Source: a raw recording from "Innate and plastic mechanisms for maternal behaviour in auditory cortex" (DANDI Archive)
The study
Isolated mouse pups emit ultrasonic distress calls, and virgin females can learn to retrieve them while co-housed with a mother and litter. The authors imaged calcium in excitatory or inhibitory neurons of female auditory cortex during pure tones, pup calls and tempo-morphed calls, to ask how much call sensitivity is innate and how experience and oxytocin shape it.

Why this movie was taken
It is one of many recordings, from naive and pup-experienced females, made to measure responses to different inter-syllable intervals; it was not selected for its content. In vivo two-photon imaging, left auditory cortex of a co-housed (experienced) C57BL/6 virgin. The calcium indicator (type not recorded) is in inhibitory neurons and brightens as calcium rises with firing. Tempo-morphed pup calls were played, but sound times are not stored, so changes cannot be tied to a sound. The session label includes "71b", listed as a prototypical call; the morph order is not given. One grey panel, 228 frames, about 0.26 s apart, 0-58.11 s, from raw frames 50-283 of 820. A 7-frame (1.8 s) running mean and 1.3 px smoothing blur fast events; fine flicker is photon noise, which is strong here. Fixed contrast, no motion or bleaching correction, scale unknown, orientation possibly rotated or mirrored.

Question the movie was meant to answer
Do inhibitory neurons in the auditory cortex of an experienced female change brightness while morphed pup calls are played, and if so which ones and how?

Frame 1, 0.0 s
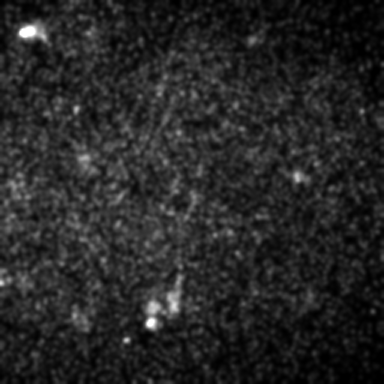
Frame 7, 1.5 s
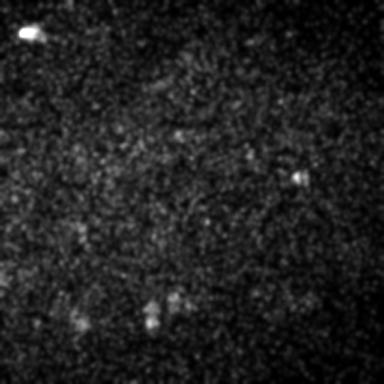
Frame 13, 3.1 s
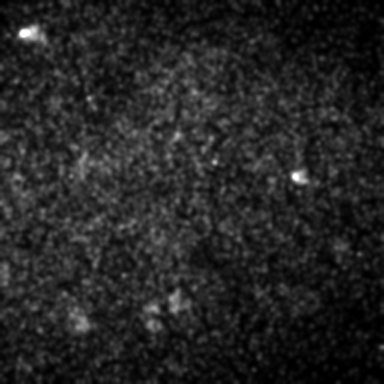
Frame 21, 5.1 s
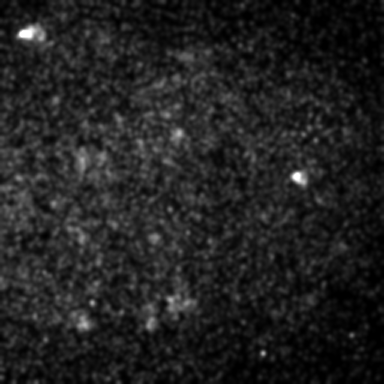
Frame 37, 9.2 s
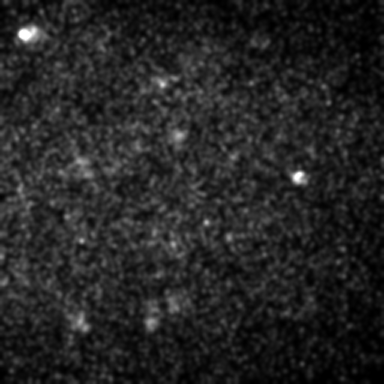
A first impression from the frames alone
The same set of structures returns together near 0, 10-12 and 20-23 s. Seen: near 0 s, 9.7-12 s and 19.7-23 s the lower stacked body is bright, the elongated soma is well defined or strengthening, and the weak edge body is detectable. The faint far patch is clearest at 10.8-12.3 s, is possible at 0 s, and appears as thin streaks near 21 s. The earlier notes treated these as separate events. Inference: the tissue may revisit one focal depth, which would weaken the stacked pair's rise at 7.7-10.8 s as the best sign of local firing. Alternatively, a small interneuron group fires together about every 10 s, as repeated sound trials or arousal could cause. Three recurrences picked by eye do not establish a rhythm, and the lower stacked body is not similarly bright when the dendrite returns at 56 s.

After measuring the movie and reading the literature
Weak spots brighten together, but not as one set
In one film of inhibitory brain cells, a few faint structures brightened together near 0, 10 and 20 seconds, but only two of the four did so every time and the group did not recur in a second film of the same field, so neither a single repeated focus nor a fixed cell group nor a steady rhythm is shown.

The first reader saw four weak structures return together near 0, 10-12 and 20-23 s. The co-variation is real in this clip, even allowing for structures being picked because they looked alike (p 0.002). But only two of the four, the lower stacked and edge bodies, return in all three windows. The elongated soma barely rises at 10-12 s and the far patch is missing at 20-23 s, when the centre cell and left punctum join instead. Nothing similar follows after 29 s (r 0.05).

The tests that would decide the cause cannot be run: there are no sound times, no depth stack and no unaveraged frames. What follows is therefore seen association, with mechanism inferred.

Focus. A profile beside the elongated soma dims in all three windows while the others brighten, as a depth change would do, and a clear excursion occurs near 16-17 s. However, twelve other regions do not take the same pattern in any pair of windows. Focus probably contributes, but one depth revisited three times is not shown, nor excluded.

A fixed interneuron group. A second recording, rec_15980475, shows the same field. There the foursome does not co-vary (r 0.10; rank 421 of 1,820). The elongated soma has the highest neuropil correlation of 16 regions in both recordings (0.62, 0.72), yet rises unusually at only 1 of 7 and 2 of 6 individual surges, so I do not claim a reliable response.

A beat every 10 s. Neuropil repeats at about 40 frames (10.2 s) in three of five other movies, surviving correction for the periods scanned, and three call files plus this one's length suggest trials of 40 frames: of the four distinct lengths, three equal 20 plus a multiple of 40 and one does not. That supports paced playback in those three movies by inference. It does not carry over to this movie, whose neuropil is not periodic (p 0.63), nor to 475 or 577. The windows' spacing near 40 frames may be trial pacing (about 40%) or chance. Only three of eight neuropil surges brought the set back.

The averaging cannot alone create the co-variation, since shifted copies keep it, but it can merge events up to about 2 s apart; the excerpt cuts the first window, and two peaks touch the display ceiling.

The nearest opened paper shows focal shifts making nearby interneuron structures brighten and dim together, and another shows that sounds can trigger small body twitches. No new principle is needed. The observation does make the 7.7-10.8 s stacked-pair rise weaker evidence of isolated local firing, since it coincides with a field-wide surge. The source paper could not be opened.

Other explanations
R1, one focal depth revisited. FOR: elongR dims as the others brighten in 3 of 3 windows (z -3.0, -4.7, -1.6); a focus or lateral excursion is visible near 16-17 s (3 px shift, right cell nearly lost); slow drift. AGAINST a single repeated depth: the state of 12 other regions does not match between windows (r 0.07, -0.26, 0.12; 0 of 3 pairs); lateral position differs (-0.75, +1.0, -1.5 px); centre cell, left punctum and upper stacked body change sign between windows. Firing in those cells could also spoil a match, so this does not exclude R1. Neutral: spot radius stays 3.7-5.0 px as brightness changes, but measured in a fixed 8-px disc, so weak. Texture similarity: 10-20 s pair above null (p <0.01), 0-10 s p 0.07, 0-20 s p 0.26, partly for R1. Removing five proxy traces lowers r from 0.46 to 0.30. Strict R1 about 20%; focus contributing at all about 70%.

R2, fixed interneuron group. AGAINST: 2 of 4 members per all windows, and 0 of 1 repeat in the same field. About 10%; a different depth in 475 could hide weak members.

R3, spontaneous arousal or movement surges spaced about 10 s by chance. Not excluded; about 40%. Shift size correlates weakly with neuropil here (r 0.38 y, 0.16 x).

R4, noise or selection by eye. For co-variation: p 0.002 after selection. For rhythm: not excluded.

R5, laser or gain change. Against: dark corners and left pair do not follow.

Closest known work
Nearest opened: PMC7318612. Micron-scale focal shifts in two-photon imaging of VIP interneuron synapses make some regions dim and others brighten together with running. Same: opposite-sign changes of nearby structures. Differs: V1 boutons, depth measured with a reference stack. Left as new here: only the particular recording; no new principle.

PMC13326863 (opened): spontaneous and tone-triggered whisking with body twitches and pupil dilation, and their representation in auditory cortex. Same: a possible route from repeated sound to arousal and motion. Differs: excitatory cells, behaviour filmed.

PMC10216262 (opened): arousal and running modulate SOM neurons in auditory cortex; pupil and running known.

PMC8387235 (opened): companion co-housing study; nothing on this point in passages read. PMC13321355 (opened): pup-call responses across the brain; nothing on this in passages read.

PMC9905016 (abstract only): sound-evoked visual-cortex activity predicted by small body movements. PMC6338468 (abstract only): neuropil of striatal cholinergic interneurons reflects collective spiking.

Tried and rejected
Failed script. Fixed foursome: rejected in 475. Gain change: rejected. Rhythm in the main movie: not supported after scanning periods. Long-period maxima near 68-69 frames are edge-of-range effects. Elongated soma as a per-surge responder: not supported (1 of 7, 2 of 6), although average correlation is high. Spot radius as a focus test: too weak to count. Top-20-spot analysis: excess pair correlation in 5 of 6 movies, so co-variation as such is common.

Processing: the 7-frame (1.8 s) mean lengthens events and makes separate ones within about 2 s look simultaneous; circular shifts keep this smoothness, so it does not by itself give the co-variation, but it hides order and onset. A single optical plane cannot separate depth from calcium. The excerpt (234 of 820 frames) cuts window A and leaves about 5.7 intervals of 10 s. Display clipping flattens two peaks.

